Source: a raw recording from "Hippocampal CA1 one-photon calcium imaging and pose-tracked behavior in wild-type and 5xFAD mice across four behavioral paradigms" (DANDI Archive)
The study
A collection of 201 sessions from 47 mice in three open-field paradigms and a contextual fear task; in some, wild-type and 5xFAD (Alzheimer's model) mice received saline or MK-801. It was made for asking how CA1 cells represent place, movement, objects and context across days, genotypes and treatments.

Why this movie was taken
It is one session of the object-enriched open field: wild-type male mouse H01, 6 months, day 1 of 4, moving freely in a 44 x 44 cm arena with four fixed objects. Dorsal CA1 is imaged through a GRIN lens with a head-mounted one-photon miniscope; GCaMP6s brightens as calcium rises. Left: fluorescence, fixed contrast. Right: local dF/F above each pixel's 30th percentile, diffuse background removed, black 0 to white +11.9%; field-wide changes show only on the left. Motion-corrected, lossy video; 7 frames averaged, about 0.35 s per frame; 2.22 µm pixels. The 59.5 s clip starts 501 s into the session. Scored visits: object 1 14.3-14.8 s; object 2 18.5-19.9; object 3 27.3-28.0, 29.9-30.5; object 4 33.6-34.5, 38.6-39.1, 43.7-45.8; corner 37.9-43.4, 48.8-49.3. Mean speed per 2 s is 1-8 cm/s. The clip was not chosen for its content. The mouse is not shown.

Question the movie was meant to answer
Where and when does CA1 fluorescence change as the mouse explores, and does any change accompany its position, speed or object visits?

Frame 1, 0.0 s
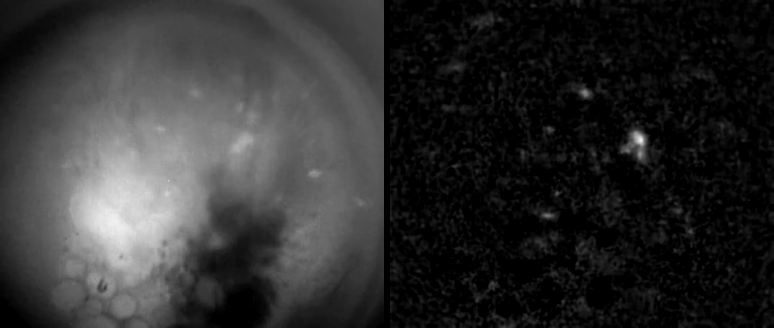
Dorsal CA1 neurons, probably mostly pyramidal cells, are sending their output through a small active minority while most of the population stays quiet. Pyramidal cells integrate input from CA3 and entorhinal cortex, with local interneurons keeping firing sparse; in other work, many fire in bursts when the animal crosses a particular place, and some respond to landmarks or objects (PMC5321734). Each burst lets calcium into the cell, and GCaMP6s brightens as it binds that calcium, then fades over a second or more, so the signal is a slow, smoothed trace of spiking. CAG is a ubiquitous promoter (PMC8426581), so some sites may be interneurons. The session asks whether such events follow where this wild-type mouse is, how fast it moves, or its visits to four objects.

At this moment one site above the dark patch carries the strongest calcium elevation, with a compact core and two weaker lobes that suggest neighbouring cells active together, or one cell plus its processes and out-of-focus light. A few isolated, soma-like spots are weaker, and the rest of the field is near its baseline. The broad glow in the raw view is probably pooled fluorescence from cells and neuropil, while the dark patch, perhaps blood or a vessel, probably hides activity beneath it. No object visit is scored now, so this activity cannot be tied to object contact.

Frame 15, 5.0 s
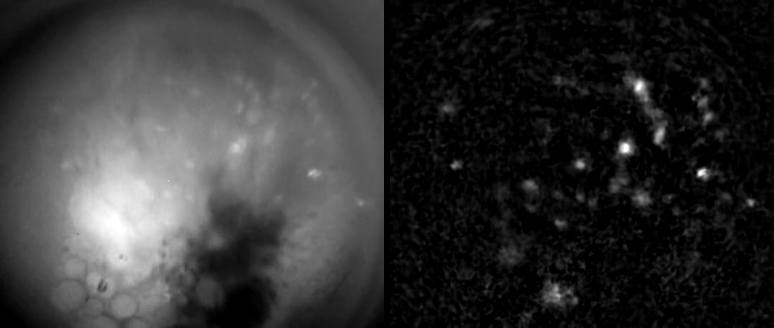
The active CA1 minority turns over within seconds: the lobed site from the start fades by 0.7 s, and a compact cell just beside it lights up by 1.8 s, stays strongest through 2.5 s, then declines slowly but is still clearly lit at 5.0 s. That fast rise and drawn-out fall fits a spike burst followed by calcium clearance and slow GCaMP6s unbinding, perhaps prolonged by further spikes. Neighbours take separate turns: a site nearer the top peaks around 3.2 s and weakens by 4.3 s, while a cell far to the left peaks near 4.3 s and is already fading. This staggering argues for individual cells being recruited independently, probably by changing place or movement input, rather than one synchronous wave.

By 5.0 s the upper site is lit again, joined by a streak reaching toward a second spot, perhaps overlapping cells or processes. The spot near the right margin also strengthens, but its earlier crescent shape could be residual motion. No object visit is scored, so object contact is not needed for this turnover.

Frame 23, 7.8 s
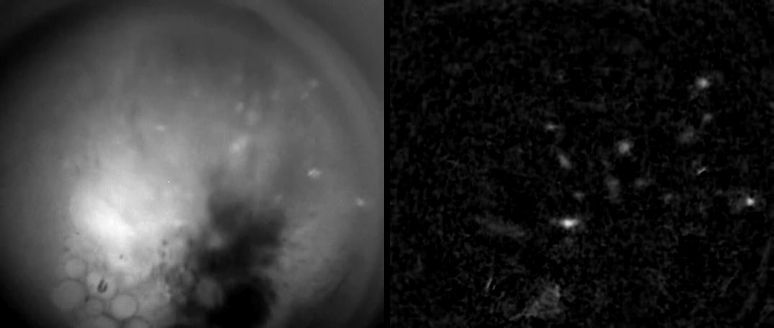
The active CA1 set swells and then thins out. One cell beside the dark patch, barely detectable at 5.3 s, is the strongest in the field by 6.0 s and mostly gone by 7.4 s. A neighbour just below it appears at 6.7 s with a curved tail, peaks near 7.1 s and is still lit at 7.8 s, so the two take turns. The tail and elongation could be a proximal dendrite, or optical blur. The cell lit since 1.8 s brightens again at 6.0 s, which supports further spiking rather than slow GCaMP6s decay alone. The earlier streak's lower end fades before its upper site, suggesting separate sources.

Between 6.7 and 7.4 s many scattered cells dim together, probably because fewer are bursting. The dimming spans the mouse's move from the wall into the centre zone at 6.9 s, so a change in place input is possible, though one crossing cannot show it. Mean speed holds at 4 cm/s. A small focus shift could contribute, since the right-hand spot shrinks to a thin, motion-like edge. The cell at the right margin nevertheless strengthens, arguing against uniform dimming. No object visit is scored.

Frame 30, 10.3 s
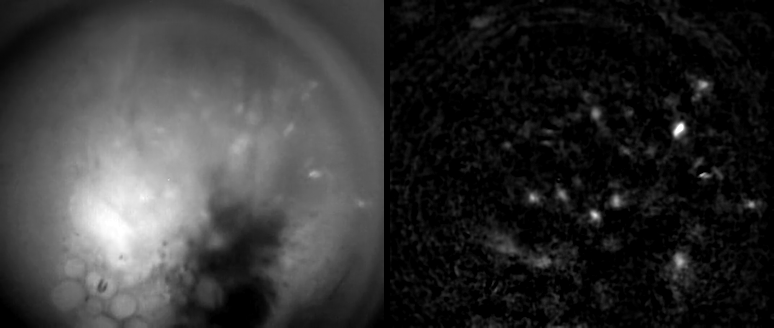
CA1 passes through a brief lull and then recruits a largely different set of cells. The tailed cell beside the dark patch holds its calcium through 8.5 s, then declines and is nearly gone by 9.6 s. A cell near the right side lights up abruptly at 8.1 s, peaks around 8.5 s and fades over the next second or so, fitting a short spike burst followed by slow GCaMP6s decay.

At 9.9 s a compact cell just above the dark patch switches on, along with an upper central cell and one toward the upper right. By 10.3 s three more cells flank the first, the upper-right cell is the field's strongest, and a diffuse, probably deeper source has grown to the right of the dark patch. These onsets within about 0.7 s suggest shared drive, such as a changed place or movement input or a network burst, so the earlier idea of purely independent recruitment looks too simple. No object visit is scored.

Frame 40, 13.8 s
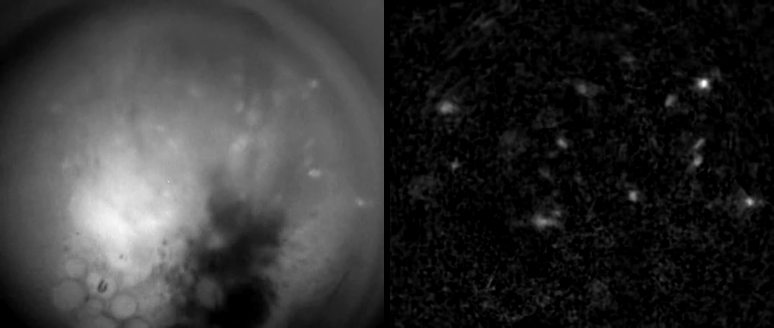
CA1 hands its activity on in short relays: the cells recruited together by 10.3 s fall away by about 12 s at different rates, and new cells replace them. The cell strongest at 10.3 s dims after a neighbour above it flares at 10.6 s, and both are faint by 12.0 s. The flanking cells above the dark patch fade sooner than the leftmost of their group, so a shared onset did not mean shared burst length.

At 11.7 s, as the mouse is scored moving from the centre zone to the wall, an elongated source over the glow and the far-left cell switch on; both peak by 12.0 s and weaken by 12.8 s, when a cell at the dark patch's upper right edge and one farther toward the upper right take over. The former fades sharply by 13.8 s while the latter stays lit, probably through further spiking. The coincidence fits a change in place input, but one crossing cannot establish it. Streaky shapes at 12.0-13.1 s may include tissue motion.

This turnover precedes the object 1 visit scored from 14.3 s; place-tuned firing on approach is also possible.

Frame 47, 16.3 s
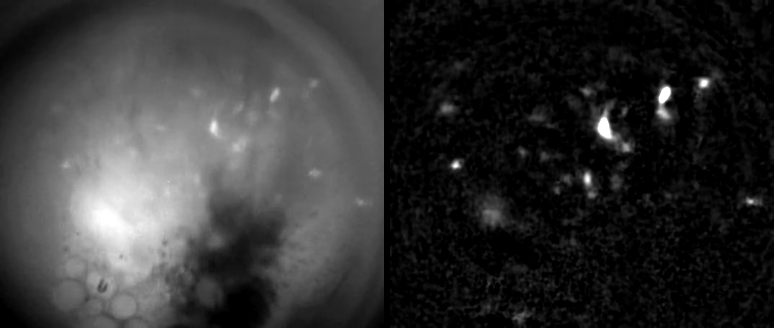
CA1 recruits a tight group of neighbouring cells around the object 1 visit, then passes activity to two much stronger sources after it ends. The group above the dark patch is barely visible at 14.2 s and clear at 14.5 s, and its members then peak in turn between 14.5 and 15.2 s, so it comprises several cells rather than one source. The far-left cell switches on sharply at 14.2 s, about when the visit begins, and stays lit past 15.9 s. The upper-right cell was already active and brightens further, suggesting continued spiking.

At 16.3 s, an upper central source surges from a weak start at 15.9 s, while one near the upper right, at the site that flared at 10.6 s, has been building since 15.2 s. Both are visible in raw fluorescence, fitting intense bursts; the central one's tapered shape could include a dendrite or overlapping cells.

The visit overlaps the clustered recruitment, but 14-16 s is also the clip's fastest stretch, averaging 8 cm/s, and the mouse enters the centre zone at 15.2 s, so object, speed and place are confounded. The larger bursts come over a second after contact ends, too late for contact-locked onset and nearer the centre entry.

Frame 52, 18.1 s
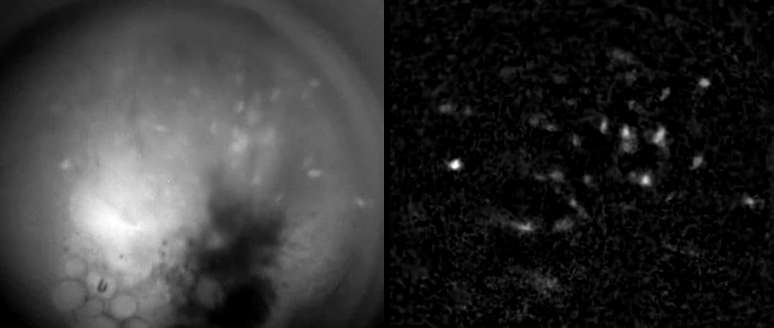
CA1's two strongest bursts die away while weaker cells nearby take over, another local relay. The upper central and upper-right sources stay intense at 16.7 s, then fall steadily to faint remnants by 18.1 s. With no clear renewed rise, this fits spiking that has largely stopped, leaving calcium clearance and slow GCaMP6s decay. The central source shrinks to a compact core as its thin upward extension fades with it, favouring one cell with a process or scattered light over several independent cells.

A pair just beside it appears by 17.0 s, peaks around 17.4 s and remains lit; two further sites to its right and below become prominent only at 18.1 s. The far-left cell dims at 16.7 s but strengthens again by 17.7 s, probably through renewed spiking. The diffuse patch over the glow becomes a curved, sharper streak, where tissue or focus shift is as plausible as activity.

All this precedes the object 2 visit at 18.5 s, so the newest recruitment may reflect approach or place, but not scored contact.

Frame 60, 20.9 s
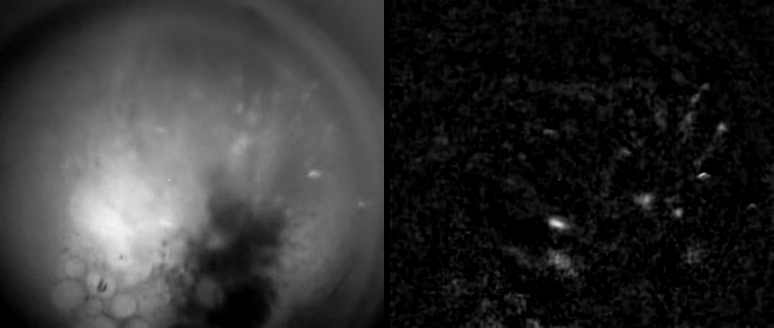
CA1 turns over much of its active set around the object 2 visit. The cell above the dark patch, already rising at 18.1 s, surges by 18.4 s, right at the scored onset, then decays to near nothing by 20.5 s. Because its rise began earlier, approach or place input fits at least as well as contact. A neighbour just below it emerges by 19.1 s and outlasts it.

Two changes fall within the visit: a diffuse, probably deeper or scattered source right of the dark patch appears by 19.1 s and fades after 19.8 s, and an upper central cell peaks near 19.5 s. The far-left cell, active around object 1 too, stays strong until 19.1 s and is lost by 20.5 s, arguing against selectivity for one object.

After the visit, an elongated source over the glow strengthens to 20.9 s while a diffuse one below weakens. Right-side crescents and streaks suggest tissue or focus shift, which may exaggerate the upper cells' loss.

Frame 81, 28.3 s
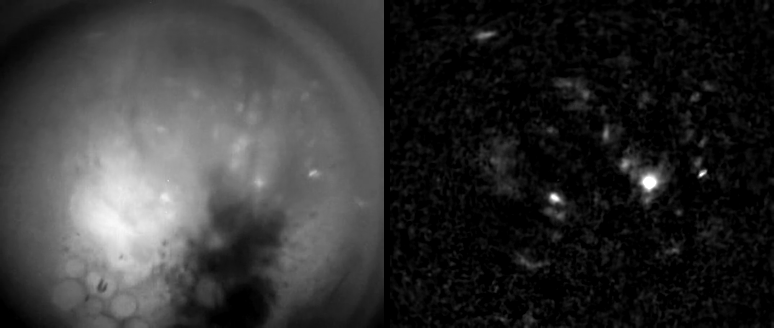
CA1 activity sinks into a lull while the mouse almost stops, then a few cells burst strongly around the object 3 visit. Mean speed falls to 1 cm/s at 22-26 s, and both the number of active sites and field-wide fluorescence decline, as expected if slowing withdraws locomotion-related drive; in head-fixed mice, CA1 event rates are also lower at rest than when running (PMC10641898). The elongated source over the glow fades to near nothing by 25.9 s, and the cell at the dark patch's upper right edge is lost by 24.8 s. By 25.9 s, one cell above the patch and the persistent right-hand spot dominate.

As the mouse moves again, the site that burst at object 2 onset re-fires, barely visible at 26.9 s but strong by 27.3 s, when contact is scored to begin. By 28.3 s the peak lies about 10 µm away, clear even in raw fluorescence and probably from an overlapping second cell; its halo may be scattered light or neuropil. A compact cell over the glow switches on only at 28.0-28.3 s, as contact ends. One site firing at two objects argues against a single-object code; approach, place and speed fit as well as contact. A diffuse patch to the left is probably out-of-focus activity.

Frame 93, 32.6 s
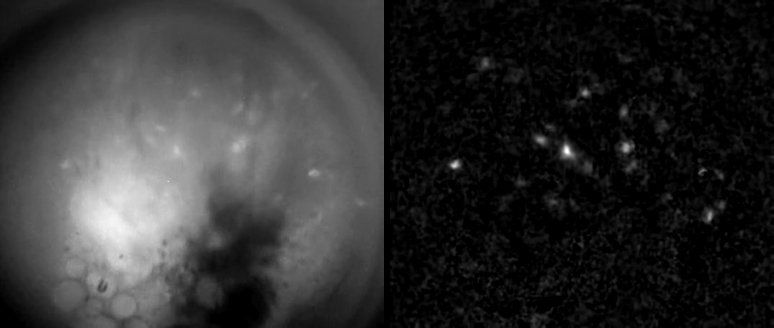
CA1 widens its active set around the second object 3 visit, then narrows it sharply as the mouse slows. The cell strongest at 28.3 s fades steadily and is nearly lost by 30.5 s, as expected once spiking stops; the source bright at 31.2 s lies about 10 µm away, at the site that burst at 27.3 s, so it is probably a repeat burst of that overlapping neighbour. It begins only at 30.8 s, after contact ends at 30.5 s. The compact cell over the glow dims by 29.1 s, rises again by 29.8 s and is nearly gone by 31.9 s. Activity around both object 3 visits fits object or place tuning, but two closely spaced visits cannot separate them.

The far-left cell switches on by 29.1 s, between visits, and remains lit at 32.6 s. It sits at the site active around objects 1 and 2, which further weakens object selectivity and suggests broader tuning.

The set is widest near 31.2 s, while the mouse averages 7 cm/s, and about halves by 32.6 s as mean speed drops to 2 cm/s, so movement input may contribute. A cell above the dark patch peaks near 31.9 s, then a central cell leads at 32.6 s, before object 4 contact.

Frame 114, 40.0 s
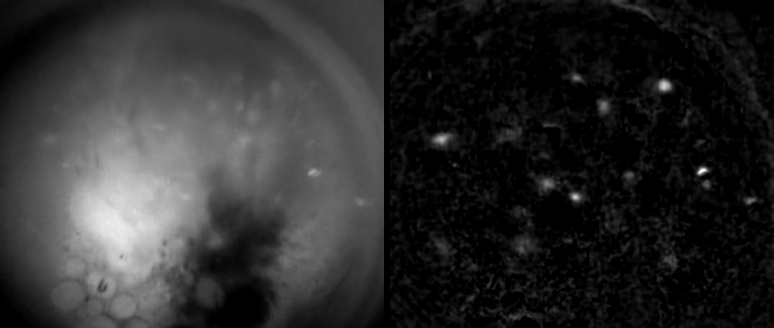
CA1 goes through at least two different active sets across the two object 4 visits. The central cell leading at 32.6 s is nearly gone by 34.0 s, when a source beside the persistent right-hand spot becomes the strongest, inside the first visit. It fades from 35.1 s and is silent at 38.6-39.3 s, around the second visit, so contact alone does not explain it. The familiar far-left cell weakens during that contact, peaks just after it at 34.7 s, is lost by 36.1 s and relights at 38.3-39.3 s, again a poor fit to object coding.

Two cells above the dark patch, about 46 µm apart, switch on together at 35.1-35.4 s and fade together, as the mouse moves from centre to wall at 35.2 s; shared drive or place input is possible. Few cells fire although the mouse averages 7 cm/s, so speed alone does not set the active number. A cell above them fires again, peaking at 37.2 s.

After corner entry at 37.9 s, an upper-right cell rises by 38.3 s, before contact, peaks at 38.6 s and recovers by 40.0 s with a new far-left neighbour. Corner place input or slowing could drive both. The raw field drops abruptly at 39.0 s, but areas outside the lens dim too, so illumination or camera level is likelier than calcium or focus.

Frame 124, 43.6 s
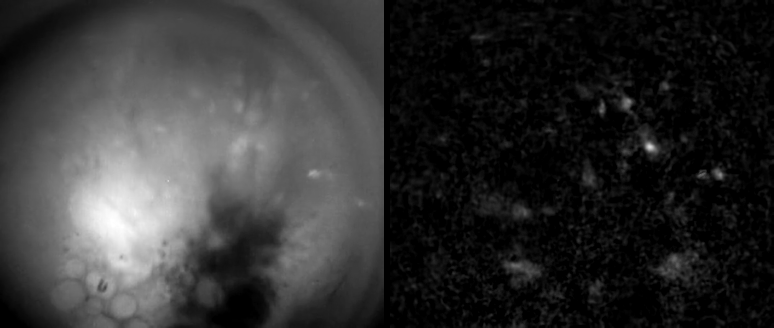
CA1 falls into a lull while the mouse is almost still in the corner, then recruits new cells as it leaves. The far-left neighbour and the pair above the dark patch decline after 40.4 s to faint remnants by 41.8 s, fitting stopped spiking followed by calcium clearance and slow GCaMP6s decay. Because the corner stay lasts until 43.4 s, being there is not enough to sustain their firing, which weakens the earlier corner-place idea. Mean speed is only 1 cm/s at 40-42 s, as in the lull before object 3, so low movement drive is a better fit, though two pauses are little evidence.

A few cells fire during the lull. An upper-left cell appears by 40.7 s, peaks near 41.5-41.8 s and then fades. The upper-right cell nearly vanishes by 41.8 s and recovers by 42.2 s, while an upper central cell brightens briefly at 42.9 s, both probably through renewed spiking. Beside the fading right-hand spot, the source that led during the first object 4 visit fires weakly at 42.5 s, away from contact.

By 43.6 s, a cell below the upper-right one has become the strongest, with another lit beside the upper central cell, and the source beside the right-hand spot is rising again. All precede object 4 contact at 43.7 s, so departure or approach fits better than contact.

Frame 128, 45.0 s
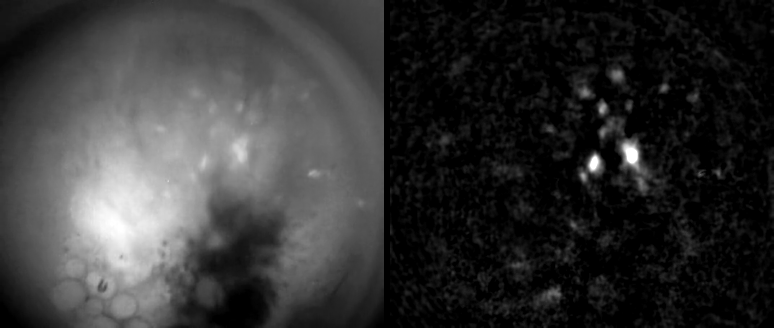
CA1 recruits a tight cluster of strongly bursting cells inside the third object 4 visit, as the cells active on leaving the corner fall quiet. The cell leading at 43.6 s is nearly gone by 44.6 s, and one over the glow peaks at 43.9 s and fades by 45.0 s. Above the dark patch, a cell preceded only by faint diffuse signal lights up sharply at 44.3 s, with a weaker neighbour below it. A second source to its right builds through 44.6 s and becomes the field's strongest by 45.0 s, clear even in raw fluorescence; its tail could be a process, another cell or scattered light.

Both strong rises follow contact onset, so contact, place and slowing all remain possible. The source beside the right-hand spot that led during the first object 4 visit fires again, peaking at 43.9 s as contact begins, at about 70% of its earlier raw rise. It had started before contact and was silent at the second visit, so it fits approach or place near that object at least as well as touch. The dominant cluster, however, was not active then, so the same object again brings a largely different set. A focus change may sharpen some cells, but would not easily explain their staggered rises.

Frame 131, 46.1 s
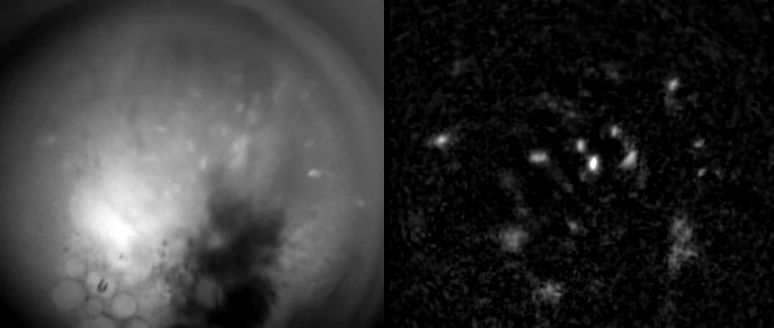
CA1 keeps relaying activity through the cluster above the dark patch during the third object 4 visit, then spreads to scattered cells as the visit ends at 45.8 s. A cell between and above the two leaders flares at 45.3 s and is weak by 46.1 s, probably a brief burst, though its quick loss for GCaMP6s could partly reflect a focus shift. The right-hand leader fades from 45.7 s to a dim wedge, whereas the left-hand one stays strong, probably through further spiking. Another neighbour switches on beside it at 45.7 s. Contact thus does not hold these cells in one shared state.

The far-left neighbour first seen in the corner, not the familiar far-left cell, and one cell left of the cluster emerge by 45.7 s and strengthen at 46.1 s, while an upper-right cell also lights up by 45.7 s. Since the far-left neighbour now fires outside the corner, it is not corner-specific. These rises begin before scored contact ends, so departure alone does not explain them; changing place, heading or speed could. Diffuse patches right of the dark patch and over the glow also grow, probably deeper cells or neuropil.

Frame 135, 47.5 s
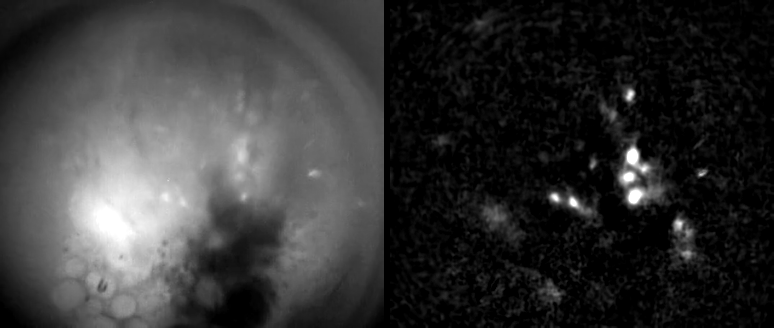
CA1 fires a tightly grouped burst after object 4 contact has ended, partly reusing a cell from the visit. The left-hand leader above the dark patch, its neighbours and the far-left neighbour fall to remnants by 47.5 s, fitting stopped spiking and slow GCaMP6s decay. Meanwhile a compact source switches on right of the dark patch at 46.4 s and holds through 47.1 s, so the diffuse patch there probably includes at least one cell near focus.

At 47.1 s three neighbours in a column at the dark patch's upper right edge light up together, and all intensify by 47.5 s, clear even in raw fluorescence. The top one sits within about 4 µm of the visit's right-hand leader and probably is that cell bursting again; the lower two are the pair that fired together at 35.1-36.5 s. A pair over the glow, one with a short tail that may be a process, and an upper cell join at 47.5 s. This near-synchrony suggests shared excitatory drive or a network burst. It follows within 0.3 s of the mouse moving from wall to centre at 46.8 s, so place input is possible, but mean speed is only 2 cm/s, so fast running is not needed. Arcs at the lens margin betray slight tissue movement. Neither contact nor corner occupancy explains it.

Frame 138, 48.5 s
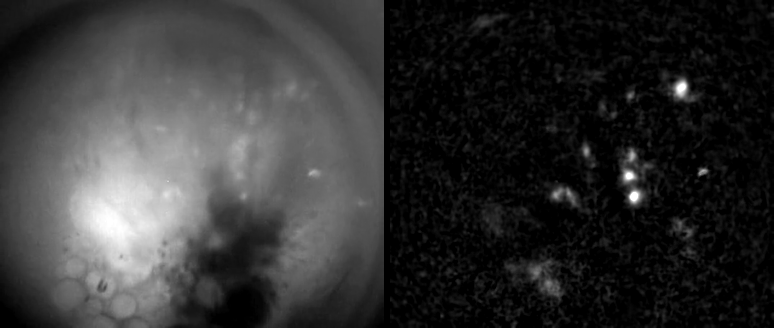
CA1 lets the shared burst beside the dark patch run down unevenly and recruits another cell far from it. In the column of three neighbours, the top cell fades steadily from 47.5 s to a weak remnant by 48.5 s, the middle one weakens more slowly and the lowest stays strongest. They switched on together but decay apart, so the common drive probably set their onset while each cell's further spiking set its duration. The upper cell and the pair over the glow also fade; the pair's tailed member stretches upward at 47.8 s, perhaps a process or an overlapping neighbour.

An upper-right cell is faint at 48.2 s and strong by 48.5 s, visible even in raw fluorescence, fitting a fresh burst. It rises just before the scored corner entry at 48.8 s, so corner approach is possible. It lies about 36 µm from the upper-right cell that fired during the earlier corner stay and is therefore a different source; that earlier cell stays quiet now, so neither follows both corner approaches.

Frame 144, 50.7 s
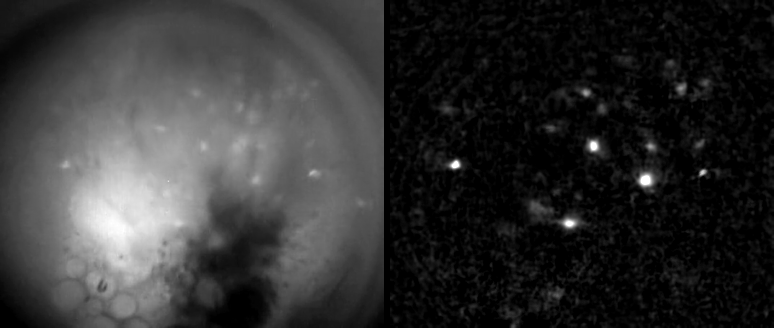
CA1 passes through a brief trough after the corner visit and then switches on a new, widely spaced set of cells. The column beside the dark patch runs down to faint remnants by 50.0 s. The upper-right cell stays strong through 49.2 s, weakens from 49.6 s and is dim by 50.3 s. Its burst thus overlaps the 48.8-49.3 s corner visit but starts before entry, so approach or place could drive it. Several upper cells glow only weakly around 49.6 s, probably from few spikes or out-of-focus bodies.

The familiar far-left cell then lights up abruptly at 50.0 s and stays bright, again without object contact. By 50.7 s three separated cells surge within about one frame, one central, one above the dark patch's right side and one between that patch and the glow; all are at most faint at 50.3 s. The second sits at the site that burst around objects 2 and 3, now far from any scored contact, so it is not object-selective. Their synchrony suggests shared drive or a network burst. It comes half a second after the mouse moves from wall to centre at 50.2 s, so a change in place input is possible.

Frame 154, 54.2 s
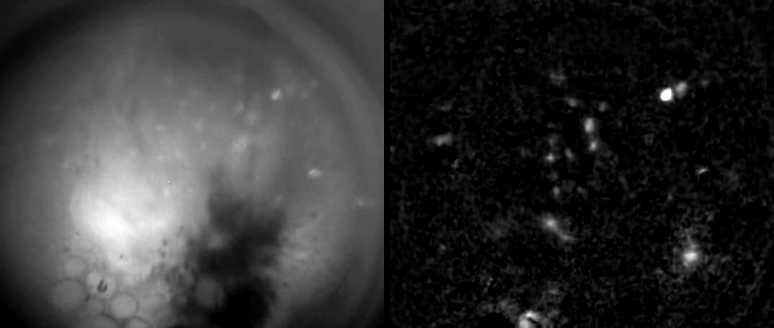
CA1 fires a second shared burst, then hands activity to a wider set led by one strong upper-right cell. The three cells that surged together at 50.7 s dim by 51.4 s. The central cell and the one above the dark patch's right side then rise again together by 52.4 s, so shared drive recurs within this episode. The latter's bursts around objects 2 and 3 came without the central cell, however, so the two are not a fixed assembly. An elongated source just above the central cell flares at 51.7 s, perhaps with a process.

By 53.1 s the upper-right cell is the field's strongest, visible even in raw fluorescence, and it holds through 54.2 s, probably through continued spiking. It sits at the site that burst at 10.6 and 16.3 s, each time in the centre zone, as now; place tuning is possible, but the mouse spends most of the clip there. Several weaker cells in the centre and over the glow light up too, then fade by 54.2 s while a compact source right of the dark patch emerges from diffuse signal. The right-hand spot thins at 53.1 s, so a focus shift may exaggerate the changeover, and the lower-edge signal is likelier motion than spiking.

No object or corner visit is scored here, so neither is needed for these bursts.

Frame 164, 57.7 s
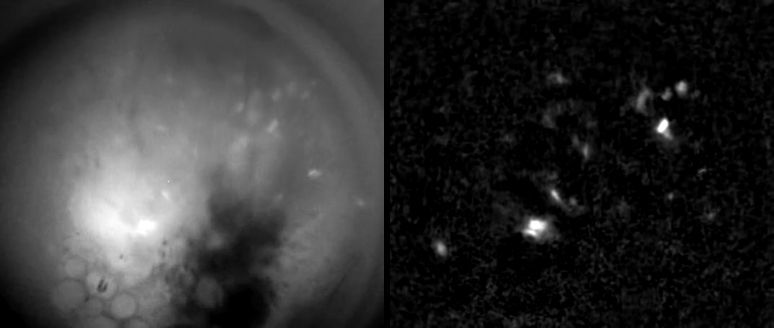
CA1 hands its activity from one upper-right cell to another, passes through a sparse moment, and then recruits a very strong source over the glow. The leader from 54.2 s fades through 55.3 s and is nearly lost by 56.0 s, while its right-hand neighbour stays lit. A cell below them, faint from 55.3 s, surges by 56.3 s and holds through 57.7 s, outlasting a single brief burst and so probably spiking on. Its short tail could be a process or a weaker neighbour.

The source right of the dark patch and the central pair decay by 56.0 s, then an elongated central source flares at 56.7-57.0 s and weakens. By 57.4 s the glow source, not evident at 57.0 s, is intense, and at 57.7 s it stands out even in raw fluorescence, its split core suggesting two adjacent cells. A far lower-left cell brightens in the same interval, so shared drive is possible. Faint arcs at the lens margin at 56.7 s suggest movement, but focus shift alone would not readily produce so strong a local rise. No visit is scored and the mouse averages only 2 cm/s at 54-58 s, so the sparse moment fits low movement, but the strong late bursts need place input or internally generated activity rather than fast running.

